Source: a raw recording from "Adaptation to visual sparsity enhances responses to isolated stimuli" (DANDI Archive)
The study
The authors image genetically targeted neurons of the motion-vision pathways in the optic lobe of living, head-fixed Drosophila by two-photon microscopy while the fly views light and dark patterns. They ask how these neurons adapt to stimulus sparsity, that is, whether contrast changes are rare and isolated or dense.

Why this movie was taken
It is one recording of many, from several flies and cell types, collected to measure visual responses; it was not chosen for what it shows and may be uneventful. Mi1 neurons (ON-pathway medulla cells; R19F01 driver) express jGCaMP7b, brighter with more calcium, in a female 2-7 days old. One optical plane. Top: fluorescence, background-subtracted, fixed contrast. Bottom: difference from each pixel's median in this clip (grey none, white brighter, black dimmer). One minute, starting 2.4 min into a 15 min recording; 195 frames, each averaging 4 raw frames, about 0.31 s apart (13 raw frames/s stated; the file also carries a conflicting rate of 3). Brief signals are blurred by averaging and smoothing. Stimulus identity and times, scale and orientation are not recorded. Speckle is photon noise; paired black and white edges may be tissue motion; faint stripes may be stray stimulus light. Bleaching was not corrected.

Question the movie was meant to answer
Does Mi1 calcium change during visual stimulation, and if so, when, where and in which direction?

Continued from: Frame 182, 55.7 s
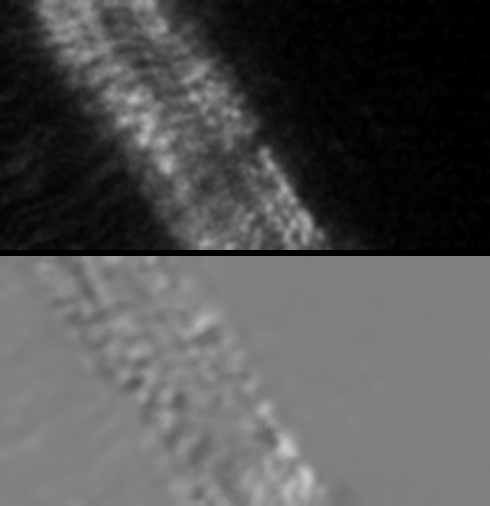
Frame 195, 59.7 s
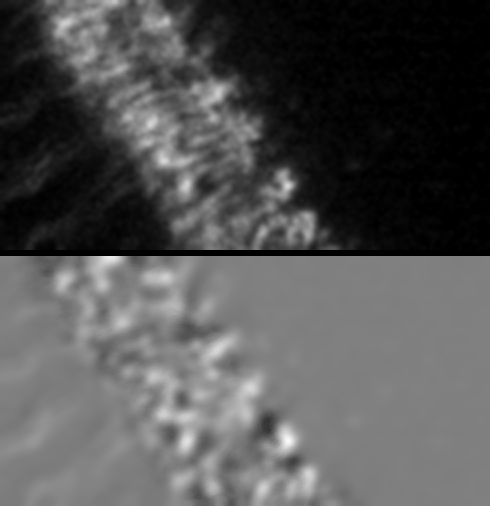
The Mi1 arbors end the minute still brightening and dimming together, on top of the to-and-fro movement of the medulla. The layer is bright at 56.0 s and loses about 14% by 56.3 s with the displaced pattern in register, crisper than before and with the neurites dimming too. After another rise at 56.9 s the tissue passes to its earlier position, with its arch and bright patch. There the layer is dim at 57.5 s and about 19% brighter at 57.8 s, the same knots and neurites in place. It climbs further, and at 59.4 s, again near this position, it is roughly 30% brighter than at 57.5 s. A rise in calcium shared by many Mi1 cells explains this best, since position hardly differs.

By 58.5 s the displaced pattern is back, and the brightest near-margin knot and the far-margin clusters lie almost where they were at 56.3 s but drawn out across the layer, so motion accounts for their altered shape. The two clusters slide together away from the cut end by 59.1 s and back by 59.7 s, keeping their spacing. The dark spots beside them therefore mark displacement, not calcium leaving neighbouring terminals.

Much of the band and the outside neurites are above their median at 59.7 s, so the clip stops on a high signal; whether it lasts is unknown.

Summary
Mi1 neurons carry ON signals through the fly medulla, roughly one cell per visual column. In other work, light onset releases Mi1 from L1's glutamatergic inhibition; calcium rises in Mi1 (PMC6845231), which excites T4 dendrites. Here jGCaMP7b reports calcium in Mi1 arbors arranged as two dense strata joined by sparser processes, with neurites leaving one margin.

Two things happen at once. The medulla moves: it visits a displaced position from the first seconds, and from about 19 s shuttles between recurring positions, loosely every 2 s. Beneath this, the whole layer brightens and dims together. It rises by nearly 30% at 18.5 s, falls by 22% in place at 20.9-21.5 s, drops by about a quarter to a minimum at 37.2 s, and then jumps at 39.7, 43.7 and 47.7 s, falling back after each jump. Further rises come at 49.8, 53.2, 56.0 and 56.9 s, and the signal climbs from 57.5 s to the end.

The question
Mi1 calcium very probably changes, in both directions, in all visible columns together. The evidence is a comparison of the same arbors in the same place: with knots in register, the layer dims by 22% (20.9-21.5 s) and 24% (35.4-37.8 s) and brightens by 28% (37.8-39.7 s) and nearly 40% (47.1-47.7 s). Knots and gaps, both strata and the outside neurites change by similar proportions. Blur or sliding would redistribute light, not change the total, and stray light would not scale with the arbors. Rises occur in different positions, and the displaced position is often dim (37.5, 41.2 and 45.5 s). Depth shifts probably add to some changes, and a change in excitation or detector gain is not formally excluded. Other Mi1 recordings from the study with steadier tissue show shared changes at least as large. The local brightening at 32.0 and 42.2 s is displacement, because dark partners lie beside the shifted clusters.

Whether these changes are visual cannot be said without stimulus times. The abrupt rises would suit light increments and the falls decrements or decay. The motion leaves responses of single columns unresolved.

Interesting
Three abrupt rises fall four seconds apart (39.7, 43.7, 47.7 s), after a minute's first half with smaller fluctuations. I am confident of their timing, less so of their cause; a stimulus that became sparser or slower at about 36 s is a guess. The stimulus log would test it directly.

The medulla moves abruptly and repeatedly, partly by sliding as a unit (32.0, 42.2, 59.7 s). I am confident of the motion but not its cause; head or proboscis muscles, or gut pumping, are guesses. Behaviour video and a calcium-insensitive red marker would test this and fully separate motion from calcium.

Varicosities form loops around unlabelled cores (23.7 s), probably Mi1 branches surrounding other columnar processes. The loops are clear, but what fills them is unknown. Co-labelling L1 or other columnar neurons would show whether each loop marks one column.

The layer's identity is open. Neurites leave only one margin, and in another Mi1 recording from the study they run to a second arbor layer farther away than the band is wide. That favours the large proximal arbor in M8-10 (PMC6079023), but M1 and M5 remain possible. A stack with a neuropil marker would settle it, and show whether the two strata differ in their calcium changes.

